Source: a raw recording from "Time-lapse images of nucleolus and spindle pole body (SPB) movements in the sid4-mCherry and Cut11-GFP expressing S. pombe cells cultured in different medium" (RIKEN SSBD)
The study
Live fission yeast (Schizosaccharomyces pombe) grown in five media (YEA with 3% glucose, the reference here; YEA with 0.04% glucose; YEA with 3% glucose and NH4Cl; EMM; EMMG) were imaged to ask how nutrients affect movements in the nucleus. Each medium was imaged on a single day.

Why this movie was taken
It is one of several EMM fields (minimal medium; ammonium is the nitrogen source in the standard recipe). Green is Cut11-GFP, nuclear envelope. Magenta, taken about 5 s after green, is listed as Sid4-mCherry (spindle pole body), but the dataset is named 'nucleolus' and the body is about 1 µm wide, so it is probably nucleolar; its identity is uncertain. Overlap is white; cell bodies are faint background. Spinning-disk confocal, 60 frames 30 s apart, 0.5 to 30.0 min after acquisition began; 0.16 µm per pixel, field about 82 µm wide. Each frame is a smoothed maximum projection of 41 planes 0.2 µm apart, so depth is lost and envelopes can look like mottled discs. Eleven wholly black frames are missing files. Contrast is fixed; bleaching and drift are uncorrected. No stimulus is recorded; temperature and time in medium are unknown.

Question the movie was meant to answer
How do the nuclear envelope and the red-marked body move and change shape, if at all, over 30 min in this medium?

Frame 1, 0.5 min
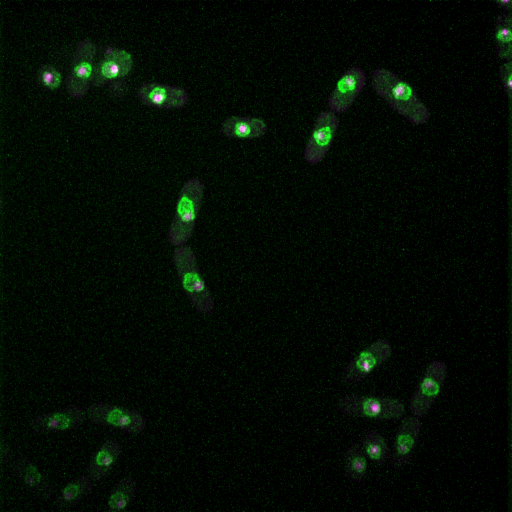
These fission yeast cells each hold a single nucleus, and that nucleus stays enclosed through division because mitosis in this species is closed. Cut11 is a transmembrane nucleoporin, so Cut11-GFP traces the envelope through its pores. From other work, interphase microtubule bundles attached to the envelope push against the cell tips, keeping the nucleus central and sometimes deforming it [PMC6829894]. The spindle pole body is one attachment site, and the nucleolus usually lies far from it. The second marker fills a body about 1 µm wide, broader than a spindle pole body should look, so it probably reports the nucleolus. The movie asks how far these structures shift and deform in minimal medium, where nutrients could alter growth, ribosome production and the forces on the nucleus.

At the start, the cells look to be in interphase: each clearly visible nucleus is single and carries one marked body, with no dumbbell-shaped or paired nuclei. Most nuclei are roundish, about 3 µm across, near mid-cell. One longer cell has a nucleus stretched along the cell axis with the body at one end. In the lower nucleus of the central pair and the right-hand nucleus of the lower-left pair, the body already sits in a shoulder at the nuclear edge. In the first of these the Cut11-GFP there is thin, as expected over a nucleolus, where pores are known to be sparser [PMC8967992]. One frame cannot show motion.

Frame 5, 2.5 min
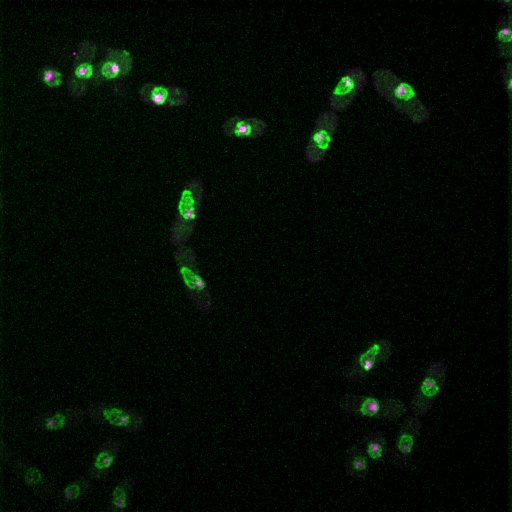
Several interphase nuclei are being drawn out along the cell axis within a minute or two, too fast for growth and more likely the work of force on a soft envelope. In the uppermost cell of the lower-right group, the envelope peaks by 1.5 min and forms a narrow extension by 2.5 min, lengthening the nucleus from about 3.4 to 4.7 µm. At the same time both nuclei of the central pair reach about 4.9 µm, the right-hand lower-left nucleus does the same, and the upper cell of the upper-right pair shows a milder point.

In each, the marked body stays at the end opposite the taper. That fits a nucleolus facing away from the spindle pole body: microtubules anchored there and pushing on one cell tip would drive that anchor toward the other tip, and in other work the envelope fluctuates most near the spindle pole body [PMC6829894]. Microtubules are unlabelled, so this is inference. Early mitotic elongation is possible, but the one-sided shape and single body argue against it. Other nuclei stay round, yet so many stretching together after little change from 0.5 to 1.5 min is notable. Chance or a disturbance shared by the field could explain it; the movie cannot tell which.

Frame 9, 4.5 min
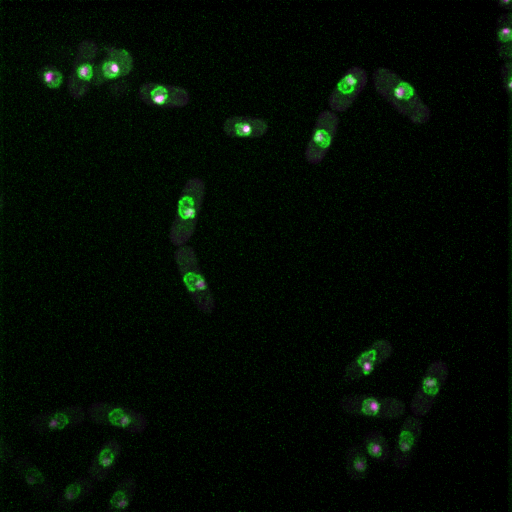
The stretched interphase nuclei are recoiling, so the deformations were brief and reversible. The lower nucleus of the central pair is blunter by 3.0 min and has lost its taper by 3.5 min, and the upper-right nucleus shortens slightly over the same time. The upper central nucleus goes from about 4.9 µm at 2.5 min to 4 µm at 4.5 min. In the uppermost lower-right cell, the narrow extension is still full length at 3.0 min and broadens by 3.5 min, but its nucleus remains angular and now narrows at the end carrying the marked body, so it has not simply rounded up.

Reversal weakens the mitotic explanation, as anaphase elongation would continue into two nuclei. It fits pushing microtubules that shrink after a minute or two at the tip, letting the envelope spring back; in other work, an envelope tethered to chromatin behaves elastically and recovers quickly once force ends [PMC6829894]. Tilting could shorten a nucleus in projection, but these narrow cells leave a long nucleus little room to tilt. The bodies mostly keep their sides over these two minutes, suggesting the envelope flexes around the nuclear contents rather than the whole nucleus turning.

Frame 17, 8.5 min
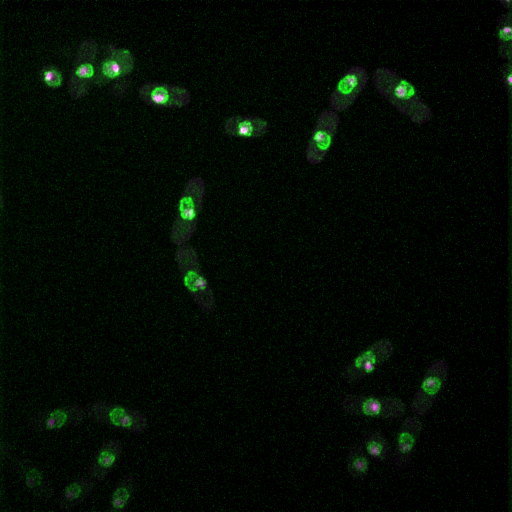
These interphase nuclei keep flexing, and the narrow side can now be the one carrying the marked body. In the lower cell of the central pair, the envelope closes around the body by 5.0 min, so the shoulder seen at the start is briefly smoothed. The body sits in a distinct bulge again at 6.5 min, and the envelope tapers toward it through 8.0 min before rounding somewhat by 8.5 min. Earlier this nucleus tapered at the opposite end, so the body does not always mark the blunt side. A push on the opposite side could drive a stiff nucleolus into the envelope, or a nearby attachment could pull the tip out; the frames cannot separate these.

The uppermost lower-right nucleus grows a second point, directed at the other cell tip from its first, with a bright Cut11 bead at 5.5 min. It is three-cornered for a few minutes, as expected if force acts at more than one site, and by 8.5 min is about 3.8 µm long and still lobed. The lower nucleus of the upper-right pair moves about 0.7 µm along its cell by 6.5 min and returns by 8.0 min, while its cell stays still. In the small upper-central cell, the envelope's longer side switches from one side of the body to the other within about 2.5 min, suggesting the nucleus rocks or turns. None divides.

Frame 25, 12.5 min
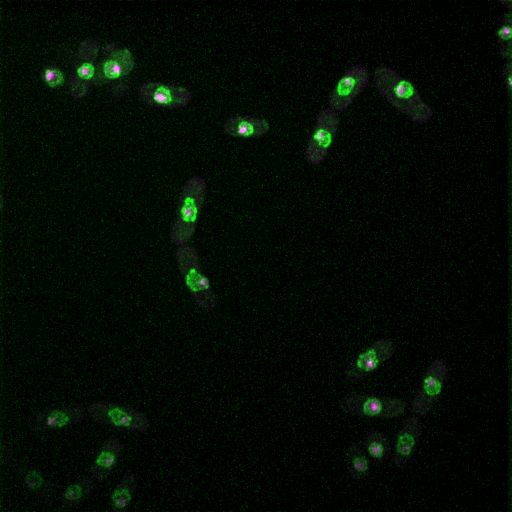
These interphase nuclei show two timescales of deformation: brief points, and a bulge that persists. In the small upper-central cell, the envelope tapers away from the marked body at 9.0 min, is rounded by 10.0 min and tapers again at 11.5 min. In the lower cell of the upper-right pair, the nucleus travels about 1 µm away from the cell's free tip between 9.0 and 11.0 min, with a small point leading at 10.5 min. By 11.5 min the point has gone, and the nucleus then moves part of the way back. Its marked body shifts less than half as far. Both cases fit short microtubule pushes followed by recoil, the second moving the nucleus as well as denting it.

The lower nucleus of the central pair differs: its body stays in a side bulge throughout, in nearly the same place as at the start of the movie. One push is too short for that. A nucleolus that simply lies in a stable outpocketing would explain it, and the weaker Cut11-GFP over the body, about four fifths of the opposite side, fits the sparser pores known there [PMC8967992] rather than a break.

Its upper neighbour narrows to about 2.5 µm and then becomes waisted by 11.0 min, while its body shifts inward from the lower end. None divides.

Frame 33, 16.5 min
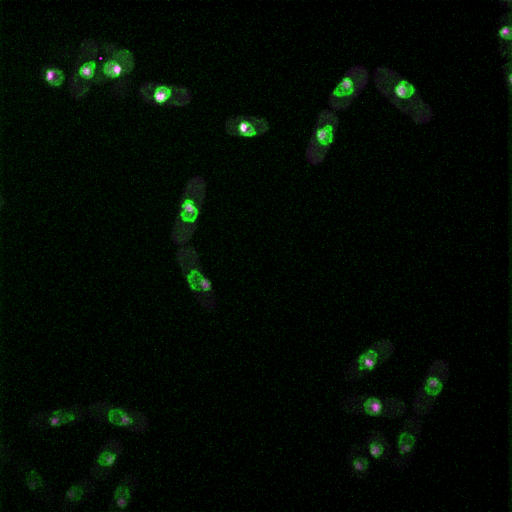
Forces on these interphase nuclei keep acting on small patches of envelope. The upper nucleus of the central pair has a narrow upper lobe through 14.0 min, becomes several-lobed with a side knob at 15.0 min, and is smoother by 16.5 min. Its marked body now sits nearer the upper end, having earlier been near the lower one, so the nucleus may have turned or its contents shifted. Several lobes suggest more than one attachment site, or slack membrane folding as the nucleus shortens.

The lower nucleus of this pair keeps its body in the side bulge seen since the start. Its opposite end points at 13.5 and 14.0 min and is blunter by 15.0 min, yet the bulge stays. The right-hand nucleus of the lower-left pair also keeps its body in a fixed shoulder. A single push therefore does not hold these bulges; a stiff nucleolus or a lasting local envelope shape is more likely.

In the upper-right pair, the lower nucleus begins another run away from its cell's free tip, about 0.9 µm between 15.0 and 16.5 min, becoming angular on its leading side. Its neighbour tapers away from its body, and the left-hand lower-left nucleus is drawn out to about 4.5 µm. These are consistent with fresh pushes. No nucleus divides.

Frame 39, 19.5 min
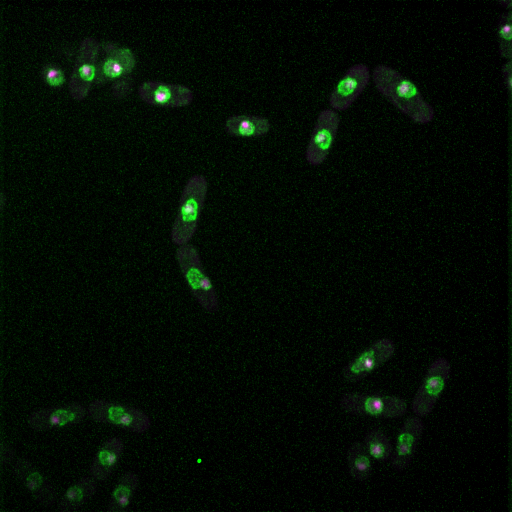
One interphase nucleus is carried along its cell and returned, while a new deformation grows elsewhere. The lower nucleus of the upper-right pair comes to a point at 17.0 min, aimed at its neighbour, just as its centre reaches its farthest from the free tip, about 1.4 µm beyond its place at 15.0 min. It is round by 18.5 min and back near that place by 19.5 min, although the cell itself does not move. The marked body makes less than half this excursion. The point leads the movement and vanishes on the way back, as expected if a microtubule pushing on the free tip drives its anchor on the envelope and then shrinks. Growth from the other side could help return the nucleus.

The upper nucleus of the central pair keeps an end knob through 17.5 min and becomes a smooth oval by 19.5 min. In the small upper-central cell, the taper has gone by 17.0 min and the marked body moves to the nucleus's flank, again suggesting rocking. The uppermost lower-right nucleus, by contrast, is drawn out by 18.5 min toward the cell tip opposite its first extension and reaches nearly 5 µm, past its body.

The lower central nucleus keeps its bulge. Cut11-GFP is visible along part of the bulge's outer rim, favouring an enclosed body over a break. No nucleus divides.

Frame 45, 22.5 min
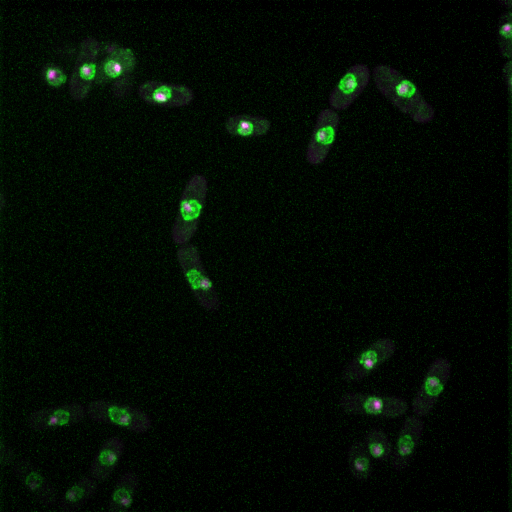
The interphase nuclei mostly relax in this interval, showing how readily the envelope recovers once a force ends. In the uppermost lower-right cell, the nucleus stays drawn out through 20.5 min, shortens by 21.0 min and is nearly round by 22.5 min, going from about 4.5 to 3.4 µm. Its marked body barely moves, so the extension seems to retract toward the rest of the nucleus, as expected if a pushing microtubule shrinks. The left-hand lower-left nucleus follows a similar course: it is drawn out away from its body to about 4.6 µm at 20.5 to 21.0 min and is down to 3.8 µm by 22.0 min. The small upper-central nucleus points briefly at 20.0 and again at 21.0 to 21.5 min, rounding after each, consistent with repeated short pushes.

In the lowest lower-left cell, the marked body swings from the end of the nucleus to its side by about 21.5 min with little change in nuclear length, so turning is the simpler reading. The lower central nucleus keeps its bulge at unchanged depth.

The upper central nucleus widens from about 3.0 to 3.5 µm and carries several bright Cut11 beads, while its body sits at one flank. Rotation could bring a broader face into view, but gathered pores or folded membrane are also possible. No nucleus divides.

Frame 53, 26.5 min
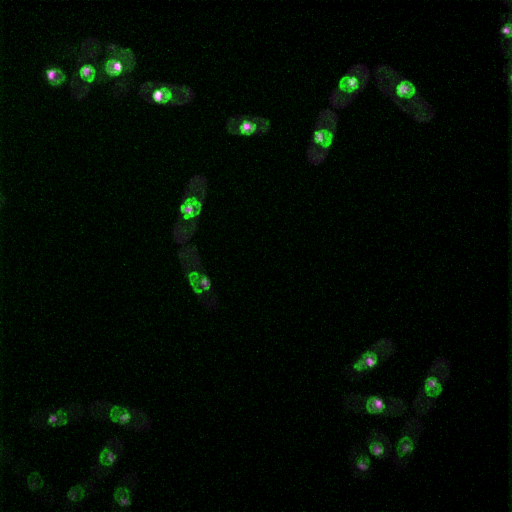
Local forces are again drawing out small parts of the envelope, and one interphase nucleus is deformed twice in the same direction. In the uppermost lower-right cell, the nucleus is compact at 25.0 min, but by 26.0 min it has a point toward the same cell tip as before, reaching about 4.5 µm while its marked body stays behind. A lasting attachment site that is pushed repeatedly would explain this return. All three lower-left nuclei that are clearly seen also lengthen, to between 4.3 and 4.8 µm at 23.0 to 23.5 min, and shorten by 25.0 min.

The upper central nucleus has a bright knob at one end by 23.0 min, which projects about 1 µm on a narrow neck at 25.0 and 26.0 min and is drawn back against the nucleus by 26.5 min. The strong Cut11-GFP may reflect folded membrane or clustered pores at a pulled site. In other work Cut11 is also recruited to spindle pole bodies from prophase to mid-anaphase [PMC5981266], so this long cell could be in early mitosis; no pole body is reliably marked to decide.

In the cell beside the upper-left cluster, the marked body swings about 65° round the nucleus between 23.5 and 26.5 min with little change in outline, best explained by rotation. The lower central bulge looks shallower in some frames, but its body is no nearer the nuclear centre than at the start. No nucleus divides.

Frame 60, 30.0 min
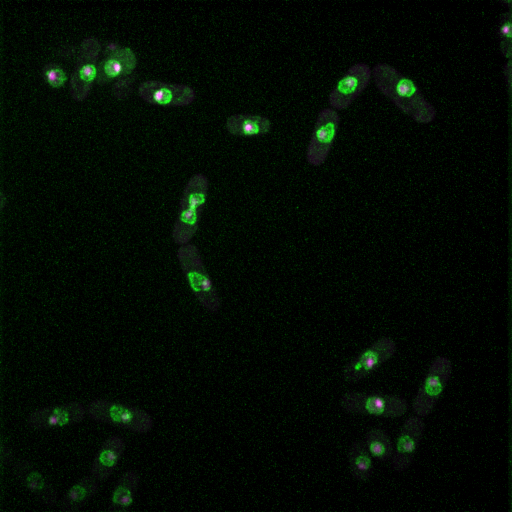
The upper central nucleus now divides by closed mitosis, the only one to do so in this movie. At 27.5 min it is still compact and knobbed. By 28.0 min the marked body has lengthened along the cell axis, by 29.0 min the nucleus is two-lobed, and by 30.0 min it is a dumbbell about 5.7 µm long with a narrow, Cut11-lined neck, having gained about 1 µm in the last minute. The second marker becomes a continuous strand joining a mass in each lobe. That is expected of a nucleolus stretched and shared between daughters, and not of spindle pole bodies, which would be separate dots at the outer ends. A lengthening spindle inside the envelope would do this, though it is unlabelled and separation is not yet seen. Mitosis lasts about 30 min in other work, from spindle assembly to breakdown [PMC6391065], so a spindle probably formed well before this elongation.

In the uppermost lower-right cell, the extension shortens at 28.0 min and narrows, so that by 29.0 to 30.0 min a bright Cut11 bead sits at its tip. Weaker Cut11-GFP still joins the bead to the rounded nucleus, which suggests a thin neck rather than a detached piece. The lower upper-right nucleus lengthens to about 3.7 µm and moves about 0.9 µm away from its free tip after 29.0 min, like its earlier runs. The lower central nucleus still holds its body in its corner.

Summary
These fission yeast nuclei behave as soft compartments that are repeatedly deformed and recover, mostly staying near mid-cell. The likely driver, known from other work but unlabelled here, is microtubules anchored on the envelope and pushing against the cell tips [PMC6829894]. Cut11-GFP shows tapers early: at 2.5 min at least five nuclei are drawn out together, the longest to nearly 5 µm, and most recoil by 3.5 to 4.5 min. Later cycles, for example at 9 to 12.5, 15 to 19.5 and 18.5 to 22.5 min, mostly differ in timing between cells, though several nuclei lengthen together again near 23.5 min. Other nuclei stay nearly round throughout.

Two nuclei, the lower central one and the right-hand one of the lower-left pair, hold the marked body in a shoulder or bulge from first frame to last, so this is a lasting shape. The upper central nucleus changes lobes, forms a knob, starts to stretch its marked body by 28.0 min and is a dumbbell at 30.0 min: closed mitosis, with separation not yet seen.

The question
Partly answered. The envelope changes shape over one to several minutes, usually reversibly (compare 0.5, 2.5 and 4.5 min; 18.5 and 22.5 min). Whole nuclei can also shuttle: the lower upper-right nucleus moves about 1.4 µm along its cell and back (15.0 to 19.5 min), with smaller trips before. In the most strongly deformed nuclei the marked body moves less than the envelope, but elsewhere it moves as much or more. It can change ends (upper central nucleus, 12.5 to 16.5 min), swing round the nucleus (cell beside the upper-left cluster, 23.5 to 26.5 min) or stretch into a strand between dividing lobes (29.5 to 30.0 min). That strand supports a nucleolar identity.

Projection hides tilt and out-of-plane rotation, 30 s sampling and missing frames miss fast motion, and a slow field drift of about 0.6 µm must be allowed for. The cause of movement is not shown, and one EMM field cannot establish a nutrient effect.

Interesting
1. From 29.0 min, a bright Cut11 bead sits at the tip of the thinned extension of the uppermost lower-right nucleus. At 30.0 min weaker Cut11-GFP still joins it to the rounded nucleus, so a pore-rich tip on a thin neck is more likely than a detached fragment. Test with a luminal ER marker, tubulin, longer imaging and electron microscopy.

2. The lower central bulge lasts all 30 min, with Cut11 over the body about four fifths of that on the opposite side and no lasting re-entry. Pores are known to be sparser over the fission yeast nucleolus [PMC8967992], which can explain the thin signal; why the body bulges is unknown. Test with a second envelope marker and a known nucleolar protein, then depolymerise microtubules and see whether the bulge remains.

3. The upper central nucleus carries a bright Cut11 knob at 23 to 27.5 min, before dividing. Cut11 is recruited to spindle pole bodies from prophase to mid-anaphase [PMC5981266], and in another field of this medium a nucleus also turned lobed and knobbed in the few minutes before its dumbbell. The knob may therefore belong to mitosis, although its size and neck also fit a membrane fold. Confidence is low, with so few cells. Test with verified pole-body and tubulin markers in many dividing cells.

